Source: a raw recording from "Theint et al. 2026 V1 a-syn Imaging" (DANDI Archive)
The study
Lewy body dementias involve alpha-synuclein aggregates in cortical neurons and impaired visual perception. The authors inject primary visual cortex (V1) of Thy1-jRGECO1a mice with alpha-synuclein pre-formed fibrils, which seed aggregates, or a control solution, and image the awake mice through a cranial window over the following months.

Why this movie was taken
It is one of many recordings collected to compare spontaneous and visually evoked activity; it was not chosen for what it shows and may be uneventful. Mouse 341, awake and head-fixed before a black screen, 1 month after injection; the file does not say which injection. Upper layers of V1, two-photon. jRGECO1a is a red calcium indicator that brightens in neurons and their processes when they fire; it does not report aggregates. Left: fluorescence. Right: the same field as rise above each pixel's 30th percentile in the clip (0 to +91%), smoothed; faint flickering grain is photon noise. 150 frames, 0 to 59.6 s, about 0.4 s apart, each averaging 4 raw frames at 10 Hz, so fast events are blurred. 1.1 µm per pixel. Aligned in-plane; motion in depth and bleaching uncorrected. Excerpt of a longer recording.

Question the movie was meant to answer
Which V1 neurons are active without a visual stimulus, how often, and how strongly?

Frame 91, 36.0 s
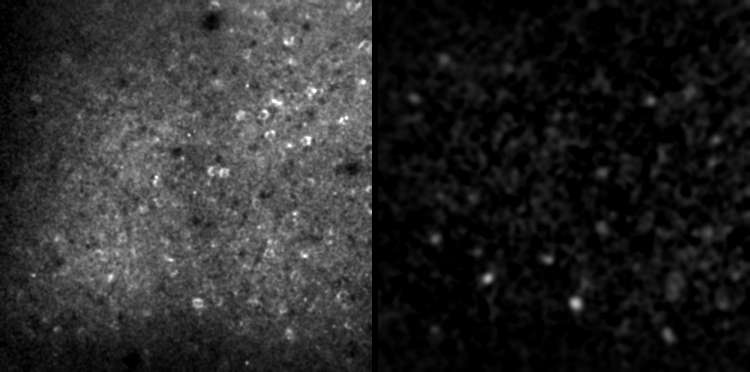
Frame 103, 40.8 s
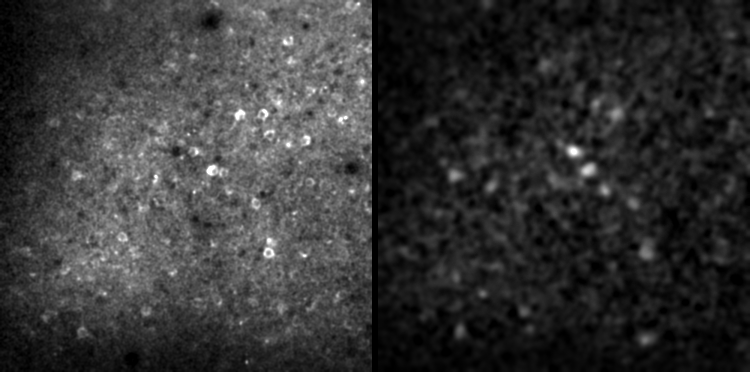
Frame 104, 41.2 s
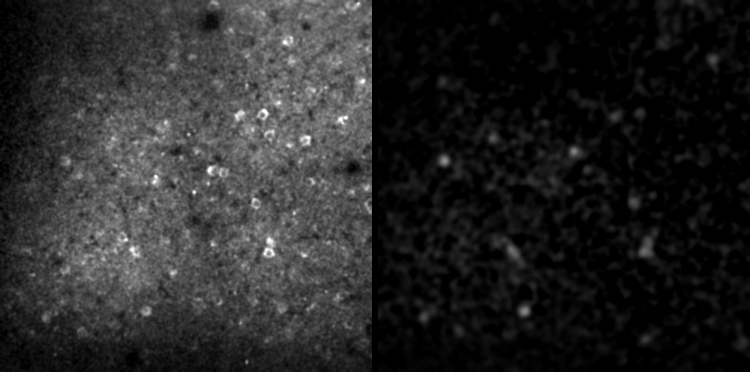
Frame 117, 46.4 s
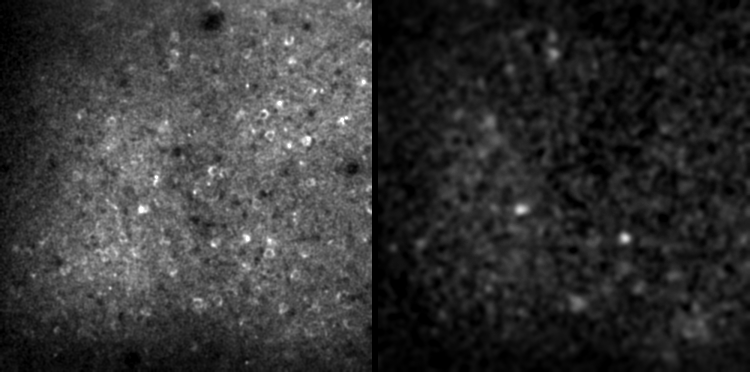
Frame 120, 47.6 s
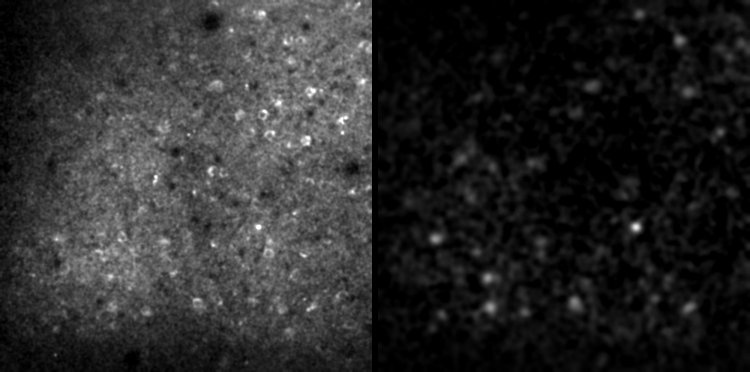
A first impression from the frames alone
A lower-left neuron that fires as shared activity ends. Frames: one compact source at the same position is raised at 36.0 s (weaker at 37.2 s), 47.6, 55.2, 58.8 and 59.6 s. The first four fall as neuropil drops from the strong shared rises near 35.6, 46.8, 54.4 and 57.6 s. It is not raised in the shown peak frames (35.6, 46.4, 54.4, 57.6 s), where many other somata are. It is not evident after the 10.0 s rise, so the pattern belongs to the second half. Inference: the cell may be suppressed during shared drive and released afterwards, or receive delayed input. Most notes treat cells as recruited by shared drive or independent of it; an offset-locked cell would be a third class. Rivals: chance with about five events, the choice of collapse frames for the sheets, and depth motion, which the notes flag at 59.2-59.6 s.

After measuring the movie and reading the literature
A late-firing neuron, but offset-locking is unproven
One mouse visual-cortex neuron brightened within about a second after 5 of 7 strong bursts of shared activity, but one of these events began inside the burst, and in most tests that allow for picking it from 133 cells the pattern could be chance.

The decisive test, the full 10 Hz recording with this cell fixed in advance, could not be run, and most corrected tests here came out against a special class of cell.

What is seen is a real neuron. A compact soma at lower left brightens repeatedly while its surroundings do not, whichever neuropil correction is used. Larger transients peak at 36.0, 47.6, 55.2 and 59.2 s. Motion does not explain them all: several event frames match the average image normally, though 46.8 and 59.2 s are disturbed.

The timing is late but loose. Five of seven strong field peaks are followed by a rise within 1.2 s, two are not, and at one of seven, 35.6 s, the cell is already up. A looser peak list gives four of thirteen. Contrary to the first reader, weak rises occur in the first half, at 10.4 s and 19.6 s. Averaging four raw frames blurs order within 0.4 s, but not the longer gaps.

Is this a third class of cell? Taken alone the neuron does lag: its correlation with the field peaks at 0.8 s, and one-cell tests give p from 0.014 to 0 of 141 shifts, although lag asymmetry does not pass (0.255). But it was picked by eye. Corrected for 133 cells, lag and peak-triggered tests give 0.53-1.0. The count of peaks followed is the strongest evidence against me: it is the highest of 133 cells, with corrected p of 0.135, or 0.043 at a stricter threshold, yet other reasonable settings range up to 1.0. Removing the 54.4 s peak alone lifts the one-cell p to 0.10-0.15. Two cells here pass p<=0.02 against about 2.7 expected, and one of 516 in five other movies.

The same field was filmed a month later. A soma at the matching place is again late-skewed, ranking 2 of 89, and is up at only 2 of 13 peaks; but it is not locked to the time after peaks (p=0.28-0.46), and ten of 89 cells there have late maxima. Whether it is the same cell is unproven.

My inference, about 65%, is an ordinary sparse neuron loosely coupled to shared activity whose few events fell on declines; a truly late neuron is about 25%. Suppression and release was not seen, and no mechanism was tested. The nearest paper I opened, PMC13171287, describes graded coupling with some weakly coupled cells following state changes; only a fixed post-peak delay would be new. The source paper could not be opened.

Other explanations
1) Genuinely late or offset-preferring neuron (about 25%). For: 5 of 7 strong peaks followed, 1 of 7 up at the peak; one-cell p 0.014 to 0/141; late skew at the 2-month matching soma (r=0.40 at +0.8 s against 0.28 at 0 s). Against: no event after 2 of 7 peaks, only 4 of 13 under looser peaks; onset within the 35.6 s peak; dependence on one event; most family-wise tests fail; the 2-month soma is not locked after peaks (p=0.28-0.46) and is up at 2 of 13 peaks.
2) Suppression during shared drive, then release (about 2%). No dip below baseline at peaks and positive zero-lag correlation, but dim resting fluorescence would hide a small dip, so this is weakly tested.
3) Depth motion making the events (about 3%). For: low structural match at 46.8 and 59.2 s; the trace correlates -0.34 with match. Against: frames 91, 92, 120 and 148 match ordinarily (0.848-0.856) and 50-110% changes are confined to the soma. Amplitude at 59.2 s may be affected.
4) Neuropil over-correction hiding peak responses (about 5%). Matters at 46.8 s, not at 54.4 or 57.6 s.
5) Indicator delay. Most cells in this movie with clear coupling peak at lag 0 (49 of 64), and Thy1-jRGECO1a half-decay is 110-180 ms; a long burst could still delay the maximum.

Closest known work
Nearest: PMC13171287 (opened, passages read), macaque V1/V4. Same: population coupling is a continuum, and some weakly coupled cells change strongly between ON and OFF states. Differs: spikes, attention task, zero-lag coupling; the passages read show no class firing at the end of shared activity. Left as new, if it were established: a fixed post-peak delay of 0.4-1.2 s in one mouse V1 cell.
PMC5946730 (opened, passages): mouse V1 two-photon; 35% of pyramidal cells correlate positively or negatively with running; warns that out-of-focus fluorescence distorts such correlations. Differs: reference is running.
PMC5030095 (opened, passages): excitatory V1 cells in darkness largely unresponsive to locomotion; no offset analysis in the passages read.
PMC6181368 (opened, passages): indicator half-decay 110-180 ms.
PMC8643497 (opened, passages): fibril-seeded mice, S1, more synchrony during whisking; different question.
PMC13735391 (not opened, search abstract only): amygdala neurons favour the late UP state under urethane.

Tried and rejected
The test the claim needs most, the full recording at 10 Hz with a motion and running record, cannot be run here.
Run: two neuropil coefficients and rings; lagged correlations; peak-triggered averages with circular shifts, whole clip and second half; family-wise correction on four statistics and 21 count settings; leave-one-peak-out; structural-match motion index; five other movies; synthetic positive control; tracking to 2 months.
Withdrawn: my first wording that the 2-month soma is bright during several peaks. At 21.2 s it is at a peak, but 35.6 and 54.8 s are one frame after one; the exact count is 2 of 13.
Set aside: the second-half result, a half chosen after seeing the events. Grating movie: weak registration (local r=0.32), little activity there, uninformative. A check failed on a software argument and was replaced by a check.
PROCESSING: averaging 4 raw frames merges order below 0.4 s and could make a within-rise onset look like a post-peak one or the reverse; it cannot create the 0.8-1.2 s gaps. The dF/F panel was not the basis of the traces. A 60 s excerpt of a 300 s recording leaves few events, and the clip ends during the largest one.

